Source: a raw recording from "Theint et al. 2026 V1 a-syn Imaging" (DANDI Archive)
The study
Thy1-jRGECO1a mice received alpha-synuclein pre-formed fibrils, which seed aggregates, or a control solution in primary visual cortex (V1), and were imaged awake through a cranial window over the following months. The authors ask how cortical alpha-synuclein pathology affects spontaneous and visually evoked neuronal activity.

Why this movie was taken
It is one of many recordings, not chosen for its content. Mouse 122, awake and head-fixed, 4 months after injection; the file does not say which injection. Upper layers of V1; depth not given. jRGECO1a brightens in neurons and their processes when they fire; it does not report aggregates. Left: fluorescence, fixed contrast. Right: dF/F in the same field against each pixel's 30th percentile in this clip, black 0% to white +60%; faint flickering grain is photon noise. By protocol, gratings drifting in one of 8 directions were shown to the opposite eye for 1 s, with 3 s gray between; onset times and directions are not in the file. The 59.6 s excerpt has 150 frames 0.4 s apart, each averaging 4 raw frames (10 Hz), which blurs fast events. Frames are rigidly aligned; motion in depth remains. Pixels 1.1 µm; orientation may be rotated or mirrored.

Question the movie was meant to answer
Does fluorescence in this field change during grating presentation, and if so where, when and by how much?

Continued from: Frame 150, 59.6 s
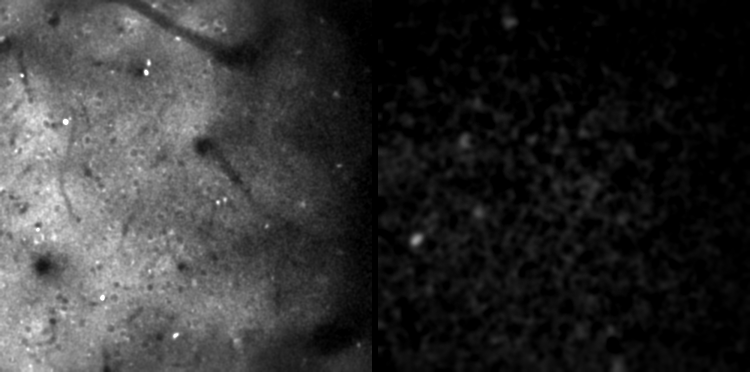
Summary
In upper-layer V1, grating and internal-state inputs make neurons spike; calcium enters, jRGECO1a brightens, then pumps and buffers clear the ion. Here the network alternated between quiet spells with sparse, single-cell firing and brief activations shared across the neuropil, which probably sums calcium in many axons and dendrites. The strongest came at about 4.4-5.6, 12.0-13.6 and 44.8-46.0 s, with diffuse rises of about 13-15%; scattered cell bodies stayed bright as the neuropil fell, the strongest reaching about +60% or more. Moderate ones (5-9%) came near 1, 17, 25.6, 29.4, 49.2, 52.8 and 57.2 s, and weak ones (2-4%) near 20.8, 33.2, 37.4 and 41 s. Most activations ended in a sharp fall, often to below baseline, deepest at 18.4 and 38.4 s (about -8 and -10%). Vessels and stable compact profiles kept their contrast through these lows, so they probably reflect pauses in ongoing firing rather than lost focus. Several bright cells recurred between events.

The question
Probably yes, though onset times are missing, so the link to gratings is indirect. Fluorescence follows a 4 s cycle through the whole clip: it rises about 0.8 s after each multiple of 4 s in the clip, stays up for about 1.2 s and falls within 0.4-0.8 s, near 2.0, 6.0, 10.0, 14.0 s and so on to 58.0 s. On average the tissue is about 4-7% brighter during this window, across the whole field and slightly more in the centre and beyond the central vessel, but single responses range from about 2% to 15%, with selected somata rising more. So regular a cycle is very unlikely by chance. Another grating recording of this mouse also repeats at 4 s, whereas two recordings in front of a black screen, one of this mouse and one of another, show no 4 s cycle. Of two other mice viewing gratings, one shows it clearly and one only weakly. The cycle at 8-9.6 s gives a plateau rather than a peak, and rises at 15.2-15.6 and 58.8 s are off-cycle, so spontaneous or arousal-linked activity is mixed in. Stimulus-locked arousal or movement remains possible. The movie cannot address synuclein's effect: the injection is unknown.

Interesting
First, the falls are as regular as the rises and often go below baseline. The end of the grating may remove drive and leave brief suppression. I am fairly sure of the timing, unsure of the cause. Recording stimulus times together with inhibitory neurons would test it.

Second, the neuropil rises in nearly every cycle while cells vary, although the same cells return: about ten positions bright at 12.0-14.0 s are bright again at 44.8-46.4 s, and two cells active at 5.2 s dominate at 25.6 s and fire again near 57 s. More reliable neuropil than somatic grating responses are known in mouse V1 [PMC5519560]. Direction tuning or fluctuating arousal could set which cells join. Repeated trials aligned to direction, running and pupil size would test it.

Third, somatic signals often outlast the neuropil, as at 5.6-6.0, 13.6-14.0 and 57.6 s, perhaps because somata fire longer or clear calcium more slowly. Meanwhile stable compact bright profiles barely follow activity, as expected of indicator in lysosomes, which is known for jRGECO1a [PMC4846379]. Confidence is moderate. Faster imaging with recorded spikes, and LAMP1 and phosphorylated-synuclein staining of the same tissue, would settle each.

